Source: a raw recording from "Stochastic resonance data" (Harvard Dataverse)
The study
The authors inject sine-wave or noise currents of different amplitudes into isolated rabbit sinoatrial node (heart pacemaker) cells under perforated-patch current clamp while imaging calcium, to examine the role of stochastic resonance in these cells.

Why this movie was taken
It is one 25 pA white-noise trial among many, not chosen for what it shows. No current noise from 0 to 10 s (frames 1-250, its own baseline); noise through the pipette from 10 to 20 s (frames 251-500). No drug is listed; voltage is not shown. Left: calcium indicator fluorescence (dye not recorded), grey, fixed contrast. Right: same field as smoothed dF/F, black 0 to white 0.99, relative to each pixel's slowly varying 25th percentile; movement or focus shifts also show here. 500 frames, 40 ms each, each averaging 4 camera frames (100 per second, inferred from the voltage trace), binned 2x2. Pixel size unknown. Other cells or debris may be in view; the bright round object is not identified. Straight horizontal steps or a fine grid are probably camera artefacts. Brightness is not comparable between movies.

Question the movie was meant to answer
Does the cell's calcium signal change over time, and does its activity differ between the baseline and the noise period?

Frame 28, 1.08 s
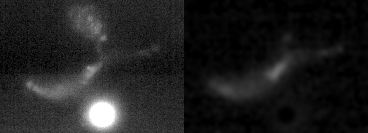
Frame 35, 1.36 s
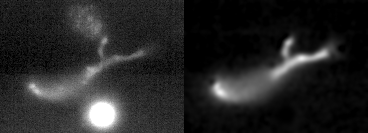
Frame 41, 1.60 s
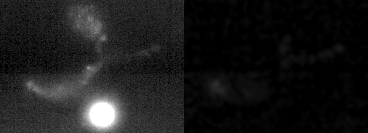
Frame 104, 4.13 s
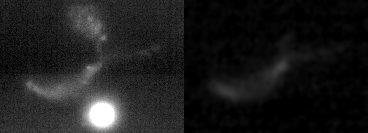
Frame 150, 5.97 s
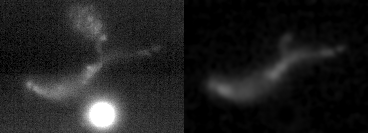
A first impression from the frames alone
A weaker calcium event precedes every full beat, usually by about 0.3 to 0.4 s. Seen, with times partly from the notes: a faint neck rise at 0.60 s precedes the beat near 1.0 s; far-end and neck releases at 5.57 s precede the upstroke near 5.95 s; a two-ended rise at 10.82 s precedes 11.10 s; a brief broad rise at 19.36 s precedes 19.68 s. The 15.55 s beat follows a low bout at about 15.0 to 15.4 s, without a clear single partner. Established: late diastolic release can bring threshold nearer through sodium-calcium exchange. Inference: calcium is often back near rest before the beat, so the first event may be a failed cycle that leaves a short favourable window (recovering ryanodine receptors, residual depolarisation, or a rebound) rather than one continuous ramp. Caveats: weak events are frequent, so chance pairing is plausible; similar pairs at 7.54/7.86 and 9.42/9.74 s did not end in a beat; only five beats are available.

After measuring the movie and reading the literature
Weak calcium flickers before beats: perhaps chance pairing
In one slow, irregular heart pacemaker cell a faint calcium flicker can be found about 0.3 to 0.5 seconds before all five full beats, but such flickers occur about once or twice a second anyway, the link is borderline after allowing for the choices made, and a second slow cell with ten beats does not show it.

The decisive test, overlaying voltage, could not be run, and the repeat test did not confirm the lag: without the original movie, 5 of 16 beats in three others had a partner against 3.8 expected (p 0.33).

Slow pacemaker cells are expected to flicker: the sarcoplasmic reticulum releases calcium locally, some releases recruit neighbours, and only occasionally is threshold reached (established). The question was whether a separate weak event reliably precedes each beat by 0.3 to 0.4 s.

The weak events are real. They are brief, confined to the cell, present in the raw panel, and not explained by the bright object's drift or by clean background. A weak peak can be found 0.29 to 0.49 s before 5 of 5 beats, but these partners are not equivalent. The 0.60 s event is near the detection limit; the 5.56 s event leads through a shoulder into the upstroke; only at 19.32 s does a strong event decay to zero before the beat. A clear separate partner holds in 2 to 3 of 5.

Such events are common. At a sensitive threshold there are 26, so a 0.2 to 0.5 s window contains one at about half of random diastolic times. Over 63 combinations of region, threshold and window, 7 reach p below 0.05; corrected for choosing the best, p is 0.079, while the median-p statistic gives 0.049. The evidence is therefore borderline, rests on five beats of one cell, and the lag came from the same data. At strict thresholds only 1 or 2 of 5 beats keep a partner.

Recording 578, ten onsets with frequent weak events, shows no excess (3 of 10, 2.8 expected), though the same test recovers planted partners. Recording 617 gives 0 of 3, or 1 of 3 in the wider window. Recording 576 gives 2 of 3 but cannot discriminate, as planting changes nothing.

The preferred account is a train of diastolic releases at about 1 to 2 per second, one of which occasionally escalates. With sensitive detection, the lags match ordinary event-to-event intervals; at mid thresholds they are shorter (p 0.02 to 0.10), which counts against this. A late-diastolic ramp is compatible with 5.6 to 6.0 s. The failed-cycle or favourable-window cause is untested.

In the passages read, the source preprint describes subthreshold calcium and voltage fluctuations amplified to threshold, with no lag analysis found. Nearest is PMC8063038, which reports failed escalation of the release ensemble between full action potentials in formerly dormant cells; PMC3695077 reports late diastolic calcium elevation before beats. The kind of event is known; only the fixed lag would be new, and it is not established.

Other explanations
(a) Late-diastolic release ramp igniting the beat, the established coupled-clock mechanism: fits 5.56-5.96 s and partly 10.8-11.1 s, so 1 to 2 of 5 beats; does not fit the return to zero at 19.32-19.68 s. Mean level before beats in 595 over four windows: p 0.045, 0.019, 0.065, 0.124 (cell), 0.115, 0.041, 0.21, 0.30 (neck); 578: p 0.42-0.76. About 15%; may coexist with the favoured one.
(b) A failed cycle opening a favourable window about 0.35 s later (the reader's idea): for it, tight lags and p about 0.01 at favourable settings; against it, corrected p 0.079, 10 of 13 cell-wide events with no beat, no excess in 578, and fewer partners at stricter thresholds. Voltage test missing. About 12%.
(c) Noise current driving both events: cannot explain the two beats before 10 s, nor the similar event count before and during noise (10 and 13). About 2%.
(d) Artefact. Drift and halo do not correlate with the cell signal (-0.03) and clean background is quiet, so the events as a class are not detector noise. Processing: dF/F is spatially smoothed, clipped at zero and relative to a running 25th percentile, which exaggerates 'return to rest' and spreads local events; the unclipped raw trace shows the same peaks. Averaging to 40 ms, and possible temporal filtering by the depositors, could merge or round events and limit lags to about 0.04 s, but would not be expected to create a 0.3 s pair (inference). Choosing five beats from one 20 s trial and the lag after seeing it could produce the pairing; that is the favoured reading. As an artefact of imaging about 1%.

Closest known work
Nearest: PMC8063038 (opened): dormant guinea-pig SAN cells with small Vm oscillations and LCR/whole-cell Ca fluctuation, early small APs, and missed ignitions preceded by failed escalation of the LCR ensemble, then full APs. Same: weak failed events interspersed with full beats. Differs: guinea pig, cAMP/beta-adrenergic stimulation, voltage shown, no fixed-lag partner in the passages read.
PMC3695077 (opened): rabbit SAN cells, 2D camera and perforated patch; LCR ensemble grows into a late diastolic Ca elevation until the AP; LCR period predicts cycle length. Differs: spontaneously beating cells, progressive ramp rather than a separate event with return to rest.
PMC13174630 (opened): source preprint; subthreshold Ca/Vm fluctuations in dormant cells; no lag test found in the parts read.
PMC4337365 (not opened; abstract opening only): general background on dysrhythmic firing.
Left as new: only the possible fixed 0.3-0.5 s partner in one cell, which is not established.

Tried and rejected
First raw-trace test ('595raw') used too low a beat threshold and split weak events into beats; redone with 0.7 (4/5, p 0.038, 0.014 and 2/5, p 0.23 for the cell at 0.25-0.45 s). A window scan gave p 0.002 at one favourable threshold, superseded by the test over all choices (p 0.079). Cell-wide versus local split did not separate beat-preceding events: 3 of 13 versus 2 of 13, Fisher p 1.0. Pre-beat mean level in 578 showed no rise. Pooled test with 595 gave 9/21 vs 5.1 expected, p 0.045 (0.2-0.5 s: 10/21 vs 7.2, p 0.14), carried by 595, which generated the hypothesis. ROI masks and thresholds were picked by eye per movie.

